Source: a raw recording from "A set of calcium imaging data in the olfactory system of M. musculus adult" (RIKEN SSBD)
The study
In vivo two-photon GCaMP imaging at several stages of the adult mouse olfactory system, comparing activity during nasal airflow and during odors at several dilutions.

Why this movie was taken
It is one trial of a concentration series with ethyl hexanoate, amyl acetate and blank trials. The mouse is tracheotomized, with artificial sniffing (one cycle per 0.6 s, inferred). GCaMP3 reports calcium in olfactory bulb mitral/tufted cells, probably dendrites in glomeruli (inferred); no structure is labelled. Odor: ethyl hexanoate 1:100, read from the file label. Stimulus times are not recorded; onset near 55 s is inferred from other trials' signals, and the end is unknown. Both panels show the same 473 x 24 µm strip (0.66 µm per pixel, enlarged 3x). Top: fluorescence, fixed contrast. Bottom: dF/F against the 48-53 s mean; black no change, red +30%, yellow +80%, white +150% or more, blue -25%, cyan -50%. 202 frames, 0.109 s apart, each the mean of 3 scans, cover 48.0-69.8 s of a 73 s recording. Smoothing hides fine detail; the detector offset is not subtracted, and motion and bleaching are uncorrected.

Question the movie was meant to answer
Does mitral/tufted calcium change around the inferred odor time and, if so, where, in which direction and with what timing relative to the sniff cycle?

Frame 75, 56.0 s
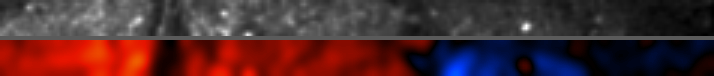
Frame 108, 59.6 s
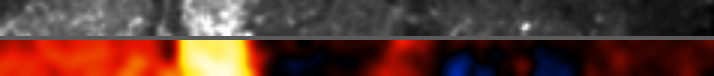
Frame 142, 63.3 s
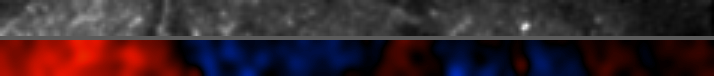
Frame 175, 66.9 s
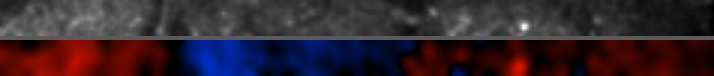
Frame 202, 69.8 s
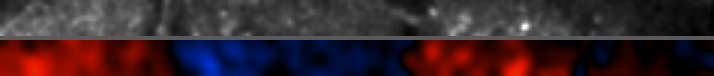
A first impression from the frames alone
After the odor the pattern partly inverts: the most excited glomerulus is low while the suppressed territory rises above baseline. Seen: from 64.8 s the strong glomerulus lies below baseline, with borders closely matching its earlier excitation. Over the same period dendrites beyond the second gap go from suppressed to above baseline, and their level grows toward 69.1-69.8 s. The notes treat the after-suppression and the recovery separately; together they resemble a negative after-image. The far end breaks the pattern, because it was excited but stays positive. Inference: rebound after inhibition combined with adaptation or lasting inhibition could produce this, possibly making the circuit sensitive to change after an odor. The sideways slide of about 1 µm certainly affects the edge of the bright spot, but explains a diffuse rise across the territory less well.

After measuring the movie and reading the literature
After an odor, only some areas reverse
After the two strongest doses of a fruity odor in one mouse (2 of 4 odor trials), the strip that had been suppressed rose slightly above its earlier level while the most excited strip lost most of its sniff rhythm, but other strips did not reverse, so this is not a general negative after-image.

Limits first: one mouse, one trial per dose, no static channel, unknown odor end, and no recording before 48 s. No test here reaches the cause.

The more secure part is the rise in the territory beyond the second gap. It occurs in 2 of 4 odor trials (ethyl hexanoate 1:100 and 1:300) and not in the blank. At 1:100 it goes from -4% during odor to +5% after 65 s and +8% at the end; blank and pre-odor windows never exceed +1.4%. Sideways drift of 1-1.5 um exaggerates a bright spot, but 93% of dim, shift-corrected pixels are still up, and a later reference leaves +7% and +4%. Axial movement remains possible.

The strong glomerulus is less clear. Its -13% shrinks to -6% when measured from just before odor, because it was already sinking; at 1:300 it shrinks to -3%, no more than in blank (-4%) or amyl acetate (-2%). Its sniff rhythm is better evidence: 0.037 to 0.009 at 1:100 and 0.049 to 0.022 at 1:300, in 10 of 10 small pieces each, with 0 of 10 in the blank. Amyl acetate also lowered it, less (0.049 to 0.032). The middle territory lost rhythm in all three ethyl hexanoate trials, 19 of 19 pieces each, though a weaker rhythm was already seen just before odor in two. Far pieces lost rhythm at 1:300 and 1:2700, and left pieces fell in amyl acetate and blank, so change of rhythm is not unique to these territories.

The pattern is not inverted as a whole. Odor and after-odor responses are unrelated (rho about 0; opposite signs in 11 of 20 pairs). Left stays positive at the two high doses, and middle ends low whichever way it responded.

The best reading is two separate after-effects: loss of sniff-following in some territories, and release with a small overshoot in another. Peripheral adaptation or lasting inhibition could give the first, and rebound the second; these are inferences. The overshoot may also be recovery, since its pre-odor rhythm was below that in blank and amyl acetate.

Nearest known is rebound in 4 of 7 odor-inhibited juxtaglomerular neurons (PMC3578271); post-odor suppression and OFF responses in mitral/tufted glomeruli are also known (PMC8474650). What may be new is the joint after-state with altered sniff-following. The probable source paper could not be read. Repeats with a red reference and 30 s of airflow after a known odor end would decide it.

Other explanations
1. General negative after-image: about 5%. For: strong and beyond at two doses. Against: no odor/after relation by 12 um bins (rho -0.01 at 1:100, +0.03 at 1:300) or over 20 territory-by-trial pairs (rho -0.06, opposite signs in 11 of 20); left stays positive; middle ends low whether its odor response was +0.046, -0.005 or -0.046.
2. Beyond overshoot is recovery from a pre-odor state already lowered (slow drift, previous trial, odor leak): about 25%. For: its rhythm before ethyl hexanoate is about 0.03, against 0.045 in blank and amyl acetate, and 0.044 afterwards only matches those; strong sinks before odor. Against: mean level exceeds the null range. Needs the first 48 s and absolute intensities.
3. Drift or focus change as sole cause of the rise: about 10%. For: sideways shift is largest in the trial with the largest rise, next largest at 1:300. Against: diffuse after correction, neighboring territories in opposite directions, returned rhythm. Axial movement cannot be excluded without a static channel.
4. Reference-window effect for the strong undershoot in level: about 60% for much of it; does not explain its rhythm loss.
5. Bleaching: unlikely; cannot raise beyond, and the blank strip reaches only -0.013.
6. Odor still present: about 15% for part of left and far positivity.
Rivals can coexist, so figures do not sum to 100.

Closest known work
Nearest: PMC3578271 (passages opened). 4 of 7 odor-inhibited juxtaglomerular neurons fired above the prestimulus level when odor ended; OFF responses also reported. Same: release with overshoot after odor suppression. Differs: single juxtaglomerular neurons, spikes, no neighboring territory losing sniff rhythm.
PMC8474650 (passages opened): mitral/tufted glomeruli, 28/500 measurements ON plus OFF, 2/500 OFF, 2/500 off-activity then suppression, 9/500 suppressed; most returned to baseline. Same: cell class, varied post-odor behavior. Differs: no sniff-rhythm after-effect in passages read.
PMC4585128 (passages opened): 30 s of odor reduces later glomerular responses for minutes, attributed to the periphery. Supports adaptation; not resting sniff rhythm.
PMC8059884 (passages opened): mitral/tufted suppression often accompanies reduced glutamate drive.
PMC5719977, PMC6397952, PMC4219419 (passages opened): background adaptation; concentration-decrement coding; nothing on an opposite after-pattern in passages read.
PMC7378796 (not opened): sniff-locking. Patterson, Lagier and Carleton, PNAS 2013, 'odor afterimage': memory-only lead, not found.
Left as new: the joint after-state, with one territory overshooting while neighbors lose sniff rhythm.

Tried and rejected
Could not be run: red reference, axial movement, recording before 48 s or after 69.8 s, repeats at one dose, other mice, known odor end, mechanism.
Came out against: general inversion; strong undershoot in level when rebased to 53-55.2 s; my first null, which left out the lowest pre-odor windows, replaced; strict confinement of rhythm loss to two territories.
Rejected: drift as sole cause; bleaching; loss of rhythm through averaging out-of-phase pieces.
Projection and excerpting: the data are a single thin plane, not a projection. Each frame is the mean of 3 scans and dF/F is blurred over 4 um; that treatment is the same in all trials, so it cannot by itself create a change within a trial, but it lowers absolute rhythm and softens borders. The excerpt and its 48-53 s reference can create an apparent undershoot, and partly did. An undeducted detector offset changes size, not sign, if constant. Gray brightness was not compared between trials because scaling seems set per movie.

